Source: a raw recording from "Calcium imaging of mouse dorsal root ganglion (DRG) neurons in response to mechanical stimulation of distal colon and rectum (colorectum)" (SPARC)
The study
The authors remove mouse colorectum with its spinal nerves and attached T12 to S1 DRGs, keep them in warm Krebs solution, stimulate the colorectum mechanically and then chemically, and image the ganglia to characterize colorectal sensory neurons and where they lie.

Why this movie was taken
It is one of many recordings, collected to survey responses ganglion by ganglion, and was not chosen for what it shows. It films the L5 DRG of mouse 20200515 (male, 23.8 weeks, saline group). According to the file name, the stimulus is mucosal shear (fluid flow along the colorectal lining); its onset is not recorded. VGLUT2 neurons express GCaMP6f (brighter when calcium rises); only a small share of a ganglion's neurons serve the colon. Top: widefield fluorescence, reduced in size. Bottom: same field, aligned, lightly smoothed, each spot's rise over baseline relative to its surroundings (black none, white 4%). This panel hides field-wide changes; movement, focus shifts, debris or dust can light it up. 175 frames, listed as 0 to 34.8 s, one in 12 of 2100 kept, so brief events can be missed. Scale is not recorded, and the record's pixel size and frame rate do not fit this file.

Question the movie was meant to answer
Do any spots in this L5 ganglion change in calcium signal during a mucosal shear recording, and if so, where and when?

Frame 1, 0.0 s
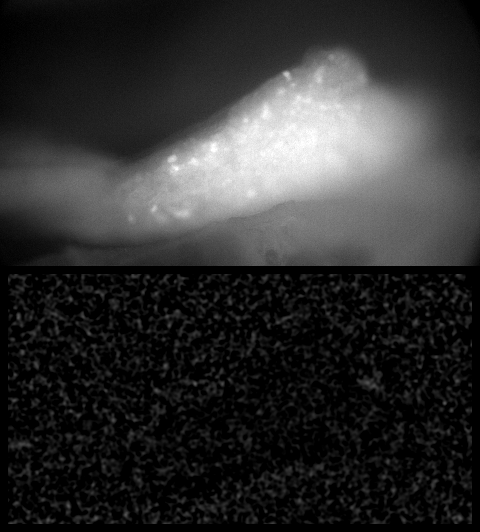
The L5 ganglion is a swelling on the spinal nerve packed with the cell bodies of sensory neurons, each sending one branch to the periphery and another toward the spinal cord. A few of these neurons probably end in the colorectum. When fluid shears the mucosa, mechanically gated channels in their endings, or signals from the epithelium, could trigger spikes that travel up the axon. A spike invading the soma opens voltage-gated calcium channels, and GCaMP6f brightens within tens to hundreds of milliseconds, then fades more slowly as calcium is cleared. The experiment asks which cell bodies, if any, report the shear.

At this moment the ganglion looks quiet. Bright somata dot its surface, especially along one margin and near the tapering nerve end, over a diffuse glow from deeper, out-of-focus neurons. Their brightness need not mean firing: it can reflect high GCaMP6f expression, raised resting calcium or damaged cells, and none of them stands out in the change map. The map holds only weak, noise-like texture plus one faint, irregular patch over the blurred thick end, beside the rounded lobe. That patch lacks a soma's compact outline, so slight tissue movement or focus drift is as likely as calcium. Whether shear has begun is unknown.

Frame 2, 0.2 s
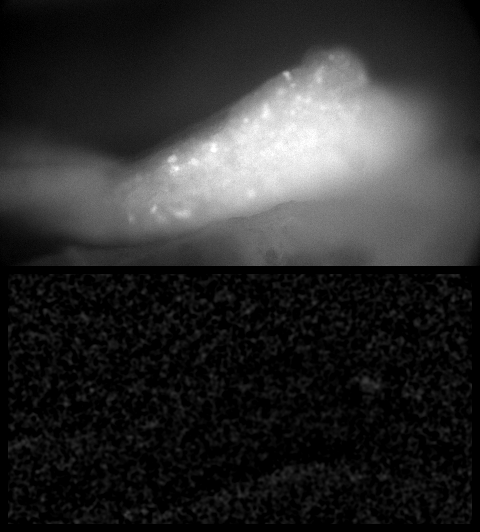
No sensory neuron in the ganglion shows a detectable calcium rise over this fifth of a second. The bright somata along the margin and near the nerve end hold their brightness, and none appears as a compact spot in the change map. GCaMP6f would normally begin to report a burst of spikes within this time, so the neurons in focus were probably silent or firing too little to register. Deep, blurred cells could still be missed.

The weak patch over the thick end persists in the same place, which makes random noise less likely, but it has not grown or taken on a sharp outline. A blurred, deep soma would look broad and soft like this, so calcium there cannot be excluded. A faint band follows the ganglion's lower border with the underlying tissue. Neurons firing together would be unlikely to trace that edge, and the in-focus ganglion has not measurably moved, so a difference in background light or focus is the better guess for the band.

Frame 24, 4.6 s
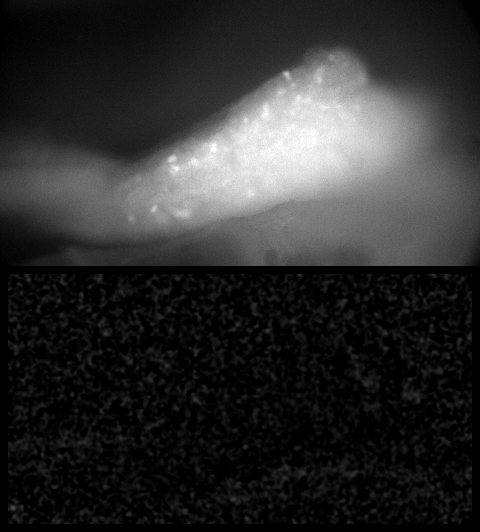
One neuron in the thick body of the ganglion probably fires briefly during these four seconds. A compact, soma-sized spot rises there from about 1.4 s, peaks at 2.2 s at roughly 0.6 to 0.7% above baseline and falls by 2.8 s, with a weaker rebound near 3.3 s. A rise within a second and a fall over about half a second fit a short burst of spikes whose calcium the soma then clears. The raw fluorescence there also rises slightly against its surroundings while the ganglion stays still, so movement is a poor explanation. The somata along the margin and near the nerve end stay quiet, and whether shear has started is still unknown.

The patch over the thick end is strongest to about 1.8 s, then weakens, while a fainter patch farther out on the same blurred flank is still barely visible at 4.6 s. Both are broad and soft, as deep, defocused somata would be, but drifting material or a focus change could look the same. The band along the ganglion's lower border persists.

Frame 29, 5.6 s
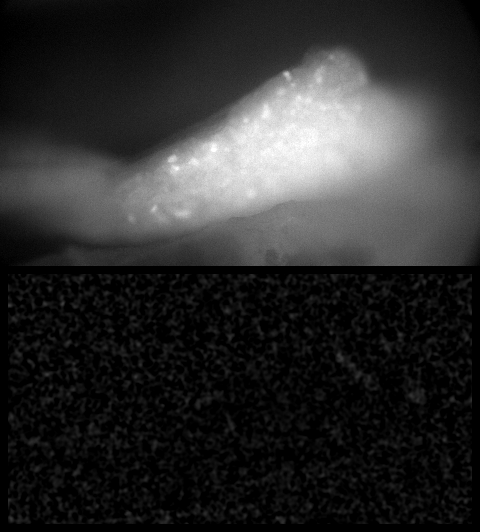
A small spot beside the rounded lobe begins to brighten as the preparation's lighting or stimulus state starts to change. The earlier patch there has become a thin oblique streak, and its upper end grows between about 5.0 and 5.6 s into a compact point. A soma near the lobe's base taking up calcium could do this, although a fold or edge remains possible while it is still part of a line. No soma along the margin or near the nerve end brightens, and the spot in the thick body has not returned.

The band along the ganglion's lower border and the weak haze over the nerve persist to about 5.2 s and weaken by 5.6 s, as the whole field begins to dim. Tissues fading together, with the ganglion hardly displaced, point to a loss of light shared by the preparation rather than neurons clearing calcium or tissue settling back. The outer flank patch persists, and a deep neuron there remains possible.

A short, faint streak inside the ganglion at 5.6 s is too brief and weak to call activity.

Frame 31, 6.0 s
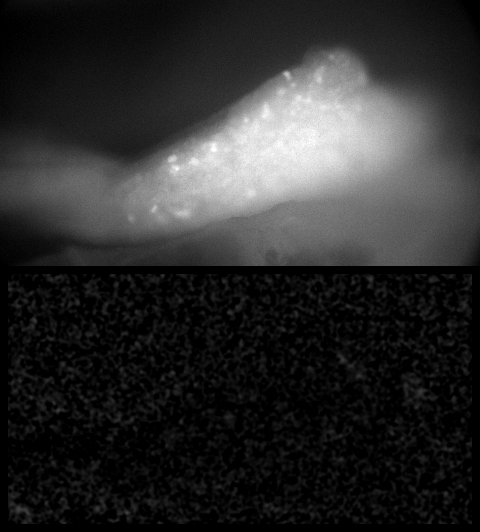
The whole preparation dims by about 3% between 5.4 and 5.8 s, which probably marks the start of the shear stimulus. This movie does not record the onset. However, the other shear recording of this ganglion dims at the same time, and its distension recordings dim for four periods of about 4 to 5 s, close to the four 5 s pressure steps used by this kind of protocol (PMC6513768). Why the stimulus should cost light is unclear.

Only the small spot beside the rounded lobe holds its brightness while its surroundings dim, so it is more than a by-product of the change. A neuron there may be raising its calcium, but its rise began slightly before the dimming, so it cannot simply be called a shear response. The other bright somata show no convincing response, and the short streak inside the ganglion fades without filling out into a cell body.

The nerve's core turns dark in the change map because it loses more light than its borders, which is not evidence about axons firing. The outer flank patch persists and looks broad and diffuse, as a defocused soma or drifting material might.

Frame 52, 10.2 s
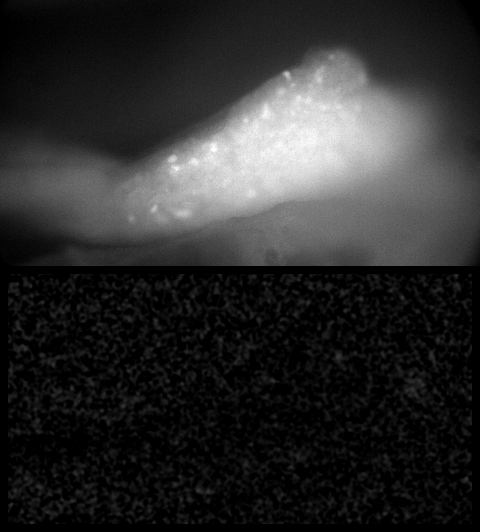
A possible neuron beside the rounded lobe keeps a raised, steady signal through these four seconds. The oblique streak shrinks to one compact, soma-sized spot by about 8 s, and this stays at roughly 0.5 to 0.8% to 10.2 s, with a short dip near 8.7 s. Raw fluorescence there is also 1 to 2% higher against its surroundings than before 5 s. In DRG somata GCaMP6f usually falls back within 1 to 2 s after spiking (PMC6513768), so calcium held this long would need continued firing. The spot lies on a tissue edge, which keeps an optical origin open, but the in-focus ganglion is not moving measurably.

If the dimming near 5.6 s marks the onset, shear has been running for about four seconds, and no soma along the margin or near the nerve end has responded detectably. The outer flank patch is still present, broad and without a clear rise or decay; sustained calcium in a deep, defocused cell or slowly drifting material could both do this.

The patch below the nerve has faded, and the nerve's dark core persists because the whole field remains dimmed.

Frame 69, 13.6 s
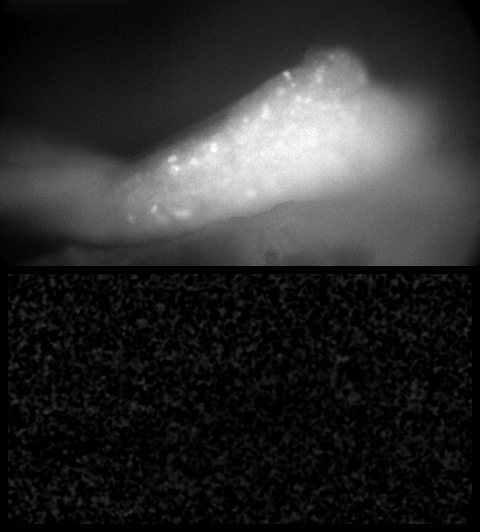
The possible neuron beside the rounded lobe holds its signal to about 12.6 s, then weakens. Its compact spot is clear at 11.4 and 12.4 s, and by 13.6 s it is lower and has an irregular outline. Having risen in about half a second and stayed up for some seven seconds, it would fit sustained firing that is now slowing, though its place on a tissue edge keeps it provisional. No soma along the margin or near the nerve end becomes a compact spot that outlasts the flicker between frames.

The outer flank patch fades from about 11.5 s and is barely above the noise by 13.6 s. Its broad, rounded shape and slow decline could belong to a deep, defocused soma clearing calcium after a long discharge, or to material drifting through the light path. A faint patch lower on the lobe's edge grows meanwhile, so these sites do not rise and fall together, as a single tissue shift would make them do.

The nerve's dark core slowly loses contrast as the field brightens slightly, so it says nothing about axons.

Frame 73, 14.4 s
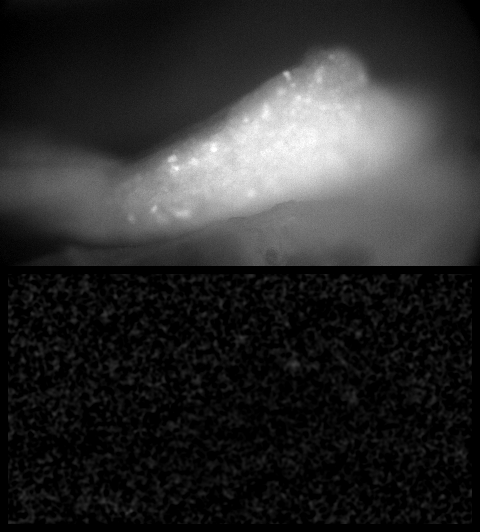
One sensory neuron starts to raise its calcium, the clearest candidate so far among in-focus cell bodies. A faint, compact spot appears at 14.0 to 14.2 s and is clearer at 14.4 s, among the bright somata near the base of the rounded lobe. Its size fits a soma, and raw fluorescence there begins to rise against its surroundings, as expected when spikes open calcium channels and GCaMP6f reports the load. It needs to keep rising or decay smoothly before I would call it firing.

Thin oblique lines return beside the lobe at 14.4 s, and weak texture is present over the blurred flank. The in-focus ganglion holds its position to within about 1% of a soma's width, however, so sideways movement is unlikely to have produced the new spot. If the dimming near 5.6 s marks the onset, this rise comes more than eight seconds into shear, late for a direct response to its start. The nerve and the other visible somata show no lasting change.

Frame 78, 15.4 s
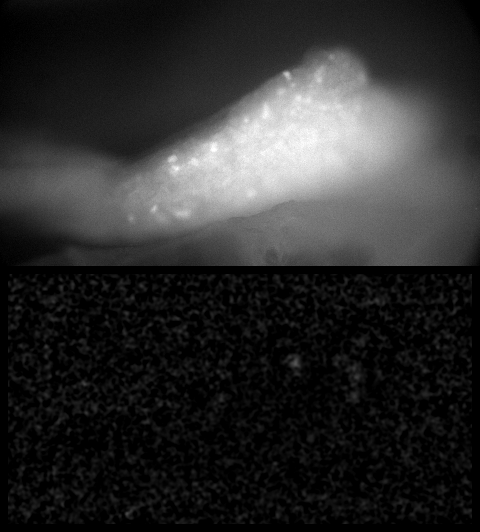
The neuron near the base of the rounded lobe gives a clear calcium rise. Its compact spot strengthens from 14.4 s to a peak of about 1% at 15.0 s and stays in place through 15.4 s, and the raw fluorescence there rises by a similar amount, near 1.4% against its surroundings. A rise over about a second would fit repeated spikes, each adding calcium before the last is cleared, better than a single spike. Glow from deeper cells dilutes the signal, so the true change in the soma is probably larger.

The other bright somata stay unchanged and the in-focus ganglion does not move, which argues against a shift. A patch at the lobe's edge with the blurred flank rises over the same second, from about 14.2 to 15.0 s. It brightens without a matching dark side, as a second, defocused soma would, though its changing outline leaves its identity open. Two neighbouring cells could be firing together. Shear has probably been running for some nine seconds, so its onset did not trigger this directly.

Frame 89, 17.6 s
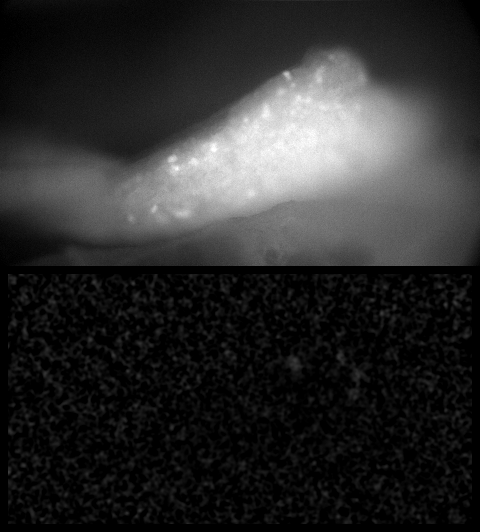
The neuron near the base of the rounded lobe still holds a raised calcium signal, which is easing off. Its spot stays in one place and is strongest to about 15.8 s, then declines unevenly from about 1% to 0.7% by 17.6 s, well above the noise. A rise over about a second and a signal lasting more than two more fit a neuron that fires repeatedly and then slows, with clearance from the soma lagging behind. One brief burst would probably have faded sooner, since GCaMP6f in DRG somata usually recovers within 1 to 2 s (PMC6513768).

The sites at the lobe's edge with the blurred flank stay lit over the same seconds, first as a patch, then as an oblique streak around 16.4 s, then as separate small spots. Several defocused cells lying close together could blur into such changing outlines, but a tissue edge could too. With the ganglion steady, this does not weaken the case for the in-focus neuron. Other visible neurons stay quiet.

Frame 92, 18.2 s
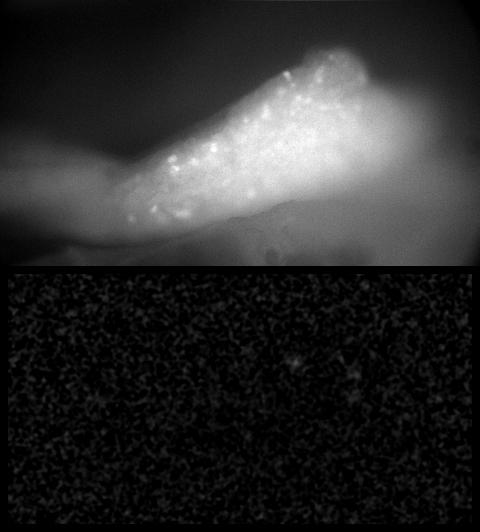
The neuron near the base of the rounded lobe keeps its calcium raised, now about four seconds after the rise began. Its spot stays over the in-focus bright somata and rebounds slightly to about 0.8 to 0.9% at 18.2 s, so the easing off pauses. GCaMP6f should largely decay within this time after one short burst, so the cell is probably still firing at a low rate or clearing a large load slowly. A small rebound on a falling signal fits a few added spikes better than slow clearance alone, though noise of this size is possible.

The patches at the lobe's edge are meanwhile breaking up and weakening, so they no longer change together with the neuron. The in-focus ganglion remains still and the raw fluorescence at the neuron is about 1% above its surroundings, so a displaced bright soma is unlikely. The nerve and other visible somata show nothing above noise.

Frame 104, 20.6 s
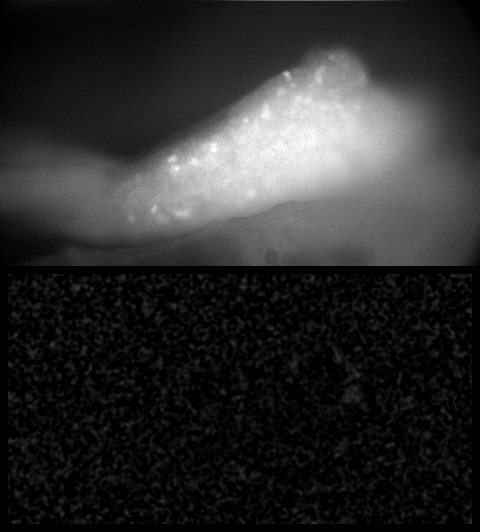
The neuron near the base of the rounded lobe is returning to baseline. Its spot holds at about 0.7% to 19.8 s, drops within about half a second and leaves only a weak, diffuse remnant at 20.2 to 20.6 s. With its start near 14.0 s, this makes a rise of about a second, a slow uneven decline and a final fall, as expected of a cell that fired repeatedly for some six seconds, then stopped or slowed, letting pumps and exchangers clear its calcium. In a distension recording from the same focal plane, a spot at the same place gives a similarly long rise that starts between two pressure steps, so this cell can fire without a stimulus and this episode need not be caused by shear.

The sites at the lobe's edge do the opposite: they break into small spots, then strengthen into an oblique streak and patch by 20.6 s. The in-focus tissue is not moving, so several blurred cells or an optical effect on the edge are better guesses than renewed movement. Other visible somata stay quiet.

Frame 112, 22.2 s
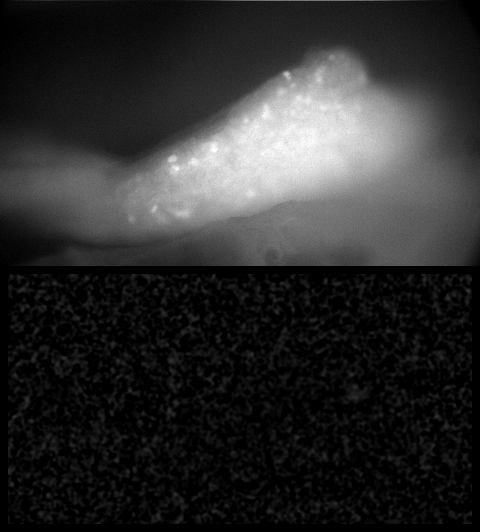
The neuron near the base of the rounded lobe finishes clearing its calcium. A weak remnant lingers to about 22.0 s, and little stands above the noise by 22.2 s, so the cell has not visibly fired again. A slow episode of six to eight seconds, with a fast rise and slower fall at a fixed place, fits neuronal calcium better than a passing tissue shift, but nothing ties it to shear.

The possible neuron at the upper end of the lobe's edge also falls silent. Its spot had been raised, with fluctuations, since about 5.2 s, is last clear near 21.0 s and is gone by 22 s. Its sixteen seconds do not end with the dimmed period, which is still going on, so the lighting change alone cannot explain it. The oblique streak through it is clearest at 20.8 s and mostly gone by 21.2 s, leaving a soft patch at its lower end, where a deep, blurred neuron could lie. The other visible somata and the nerve show no lasting change, so no wider recruitment of sensory neurons is detectable.

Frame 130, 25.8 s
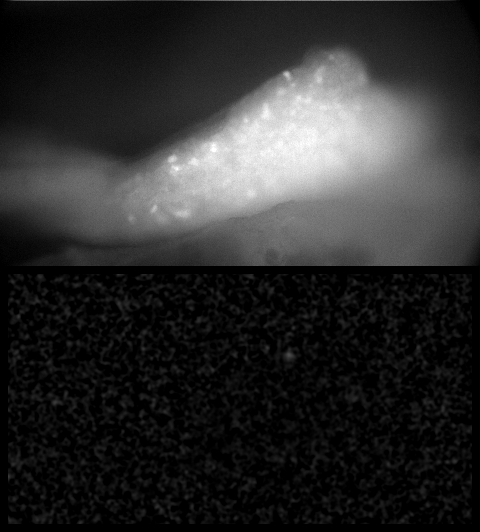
A second neuron near the base of the rounded lobe raises its calcium. A compact, soma-sized spot climbs from 25.2 s and stands well above the noise at 25.8 s, about one spot's width from the neuron that was active between 14 and 20 s, closer to the ganglion's margin. The first cell's place stays dark, and the ganglion has not moved by more than about 1% of a soma's width, so these are neighbouring cells rather than one cell firing twice. A rise within 0.6 s fits a fresh burst of spikes opening calcium channels faster than the cell can clear the load, and the raw fluorescence there brightens too. If the dimming near 5.6 s marks the onset, shear has been running for some twenty seconds, so this is not a response to its start.

The patch low on the lobe's edge brightens separately: it is clearest at 23.4 to 24.0 s, weakens by 24.6 s and stays faint as the new spot appears. A deep, blurred neuron could lie there. Other visible somata and the nerve stay quiet.

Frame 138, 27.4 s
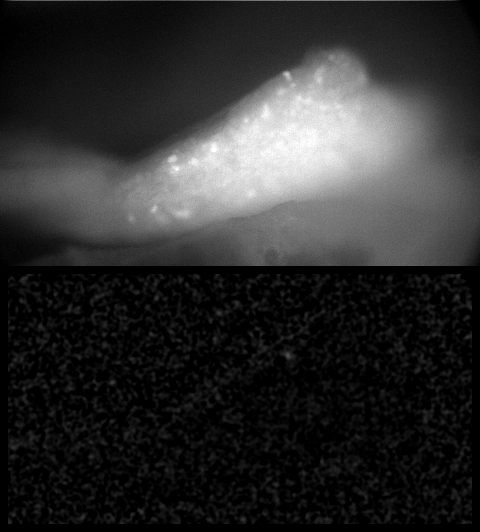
The second lobe-base neuron holds its calcium rise and begins to clear it. Its spot peaks near 1% at 26.4 to 26.6 s and then declines unevenly, still clear at 27.4 s, with a matching rise of just over 1% in the raw fluorescence. A fast onset and slower, uneven fading would fit a burst of spikes followed by clearance, perhaps with a few later spikes. The neuron active from 14 to 20 s stays near baseline. A much fainter flicker near the thick-body neuron at 26.4 to 26.8 s is too weak to call.

At 27.4 s the whole field brightens again by about 2.5%, close to its level before 5.4 s. If the dimming marked the start of shear, this probably marks its end, and the neuron's rise then began about two seconds before the end. A faint line appears along the ganglion's upper margin in the same frame, with a displacement of only about 1% of a soma's width. The line therefore belongs to this light and position change, and it comes too late to explain the spot. The patch beside the lobe has sunk into noise.

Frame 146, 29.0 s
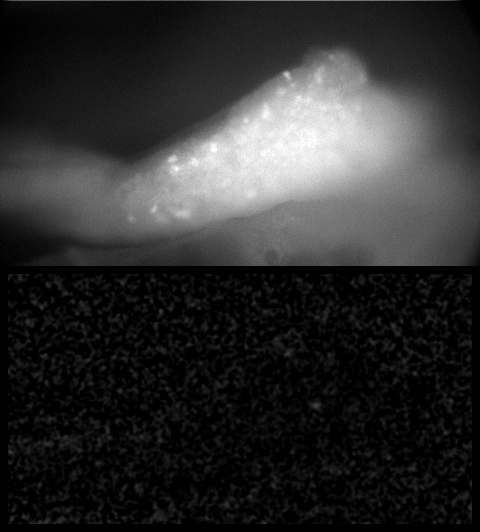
The neuron in the thick body of the ganglion raises its calcium again. A compact, soma-sized spot climbs from 28.4 s and holds at about 0.7 to 0.8% from 28.8 to 29.0 s, at the same place as the brief rise near 2.2 s and well away from any edge. A local rise within about 0.4 s fits a burst of spikes, and the raw fluorescence there rises slightly. If the brightening at 27.4 s marks the end of shear, this burst comes about a second later. The same neuron was active before the probable onset, so spontaneous firing is at least as likely as a response to the flow stopping.

The second lobe-base neuron is clear to about 28.0 s and weak by 29.0 s, a gradual fall that fits clearance. The line along the upper margin fades over the same time.

Faint haze also lies along the nerve again. It returns with the field-wide brightening, as it was before 5.4 s, so it reflects light rather than active axons.

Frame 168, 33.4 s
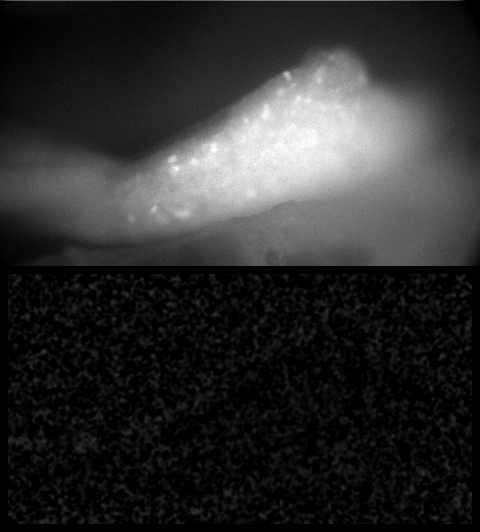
The thick-body neuron ends its second calcium episode while another possible neuron lights up in the rounded lobe. The thick-body spot holds to about 29.8 s, then fades over more than a second, with a faint remnant until about 31.2 s. Some two and a half seconds of signal, with a rise faster than the fall, fit a short burst of spikes followed by clearance.

In the lobe, a compact, soma-sized spot rises from 30.2 s, peaks near 0.7 to 0.8% at 30.6 to 30.8 s and fades by about 32.0 s. The raw fluorescence there rises by roughly 1.5% against its surroundings, and the lobe stays in place, so a brief burst in a neuron is the better reading. If shear ended near 27.4 s, this cell fired about three seconds afterwards, which gives no support for a direct response to flow.

The second lobe-base neuron fades to a trace that still flickers near 31.7 s. Weak haze over the nerve and texture at the adjoining margin persist through 33.4 s with the brighter field, so they do not show axonal firing.

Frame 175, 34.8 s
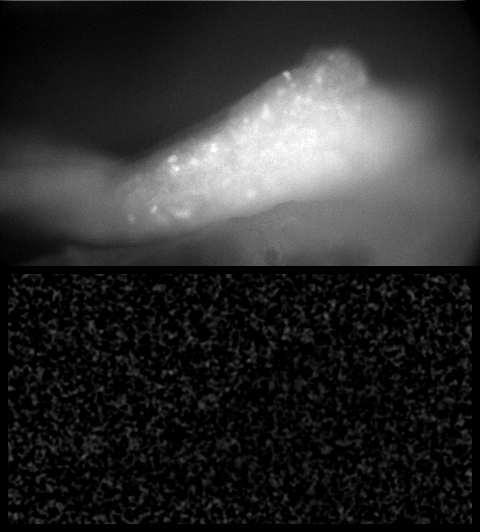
The ganglion's sensory neurons end the recording almost quiet. Only the site in the rounded lobe may rise again, weakly, from about 33.6 to 34.6 s; no other soma forms a compact spot that lasts. A faint line along the ganglion's upper margin at 33.6 s is gone by 34.0 s, and haze over the nerve lingers with the brighter field, so neither is evidence of firing axons. The stronger speckle at 34.8 s covers empty background as well as tissue, so it is noise, probably from less smoothing at the end of the recording, not neurons firing together.

Over the whole movie, three places hold good candidate neurons: one cell near the lobe's base at about 14 to 20 s, its neighbour at 25.2 to about 29.5 s, and the thick-body cell near 2.2 s and again at 28.4 to 31 s. A spot in the lobe at 30.2 to 32 s and one at the lobe's edge from 5.2 to 21 s are weaker candidates. All are near 1% or less. None begins cleanly with the field-wide dimming at 5.4 to 5.8 s that probably marks shear onset, and the thick-body cell fired before it, so none can be assigned to shear. Weak, brief or deep responses could have been missed.

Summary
Each L5 sensory neuron links peripheral tissue to the spinal cord, and a small share probably serve the colorectum. Shear could open mechanically gated channels in their endings or act through the epithelium. Spikes invading the soma would admit calcium and brighten GCaMP6f until pumps and exchangers clear it.

Most visible neurons stayed quiet throughout. A neuron in the ganglion's thick body brightened briefly near 2.2 s and again from 28.4 to about 31 s. A neuron near the base of the rounded lobe rose within a second from 14.0 s, declined slowly and fell after 19.8 s. Its neighbour, about one spot's width away, rose at 25.2 s, peaked near 26.5 s and was weak by 29 s. A spot inside the lobe lit up from 30.2 to 32 s. A small spot on the lobe's edge stayed raised from about 5.2 to 21 s, and broader, blurred patches came and went on the flank. The in-focus ganglion moved by no more than about 2% of a soma's width, so movement explains little of this.

The whole field dimmed at 5.4 to 5.8 s and brightened at 27.4 s. The nerve haze, the lower border band and the line along the upper margin at 27.4 s go with these steps.

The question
Yes, some spots change. The best are the two neighbours near the lobe's base (14.0 to 20 s, 25.2 to about 29.5 s) and the thick-body cell (1.4 to 2.6 s, 28.4 to 31 s). Each is soma-sized, fixed in place, at or below about 1%, and faintly visible in raw fluorescence too. The lobe spot (30.2 to 32 s) is weaker, and the edge spot and flank patches cannot be told from blurred cells, tissue edges or drifting material.

Whether shear caused any of them is not shown. The onset is unrecorded, but the dimmed period of about 22 s probably marks the stimulus: the other shear recording of this ganglion dims at the same times, and its distension recordings dim in four periods of about 4 to 5 s, close to that protocol's four 5 s steps (PMC6513768). On that reading, the lobe-base cells rose about 8 and 20 s into shear, and the thick-body cell fired before it and after it. In earlier work on this kind of preparation only 7 of 791 colorectal neurons were in L5, and none of those answered to shear (PMC6513768), so a lack of shear-locked L5 responses would be expected. Deep, weak or brief responses may have been missed.

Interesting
1. Two of these cells may fire spontaneously. In a distension recording of the same focal plane, the first lobe-base site and the thick-body site light up again at the same positions, the first starting between pressure steps and the second before the first step. Ongoing activity in the cut preparation, or inputs from other tissues, could explain this. Confidence is moderate that they are neurons and low about the cause. Recordings without any stimulus, and with the nerve blocked, would test it.

2. The first lobe-base episode lasted about six seconds, against about one and two and a half seconds in the thick body. GCaMP6f in DRG somata usually recovers within 1 to 2 s (PMC6513768), so the long signal suggests continued firing, though slow clearance is possible. Traces from all 2100 frames, with spikes recorded at the same time, would separate these.

3. The edge spot rose just before the probable stimulus onset and outlasted the first lobe-base episode. It could be a cell with sustained firing or an optical effect at a tissue edge. Confidence is low. Repeated, time-stamped shear at several focal depths would show whether it is a soma and whether it follows the flow.

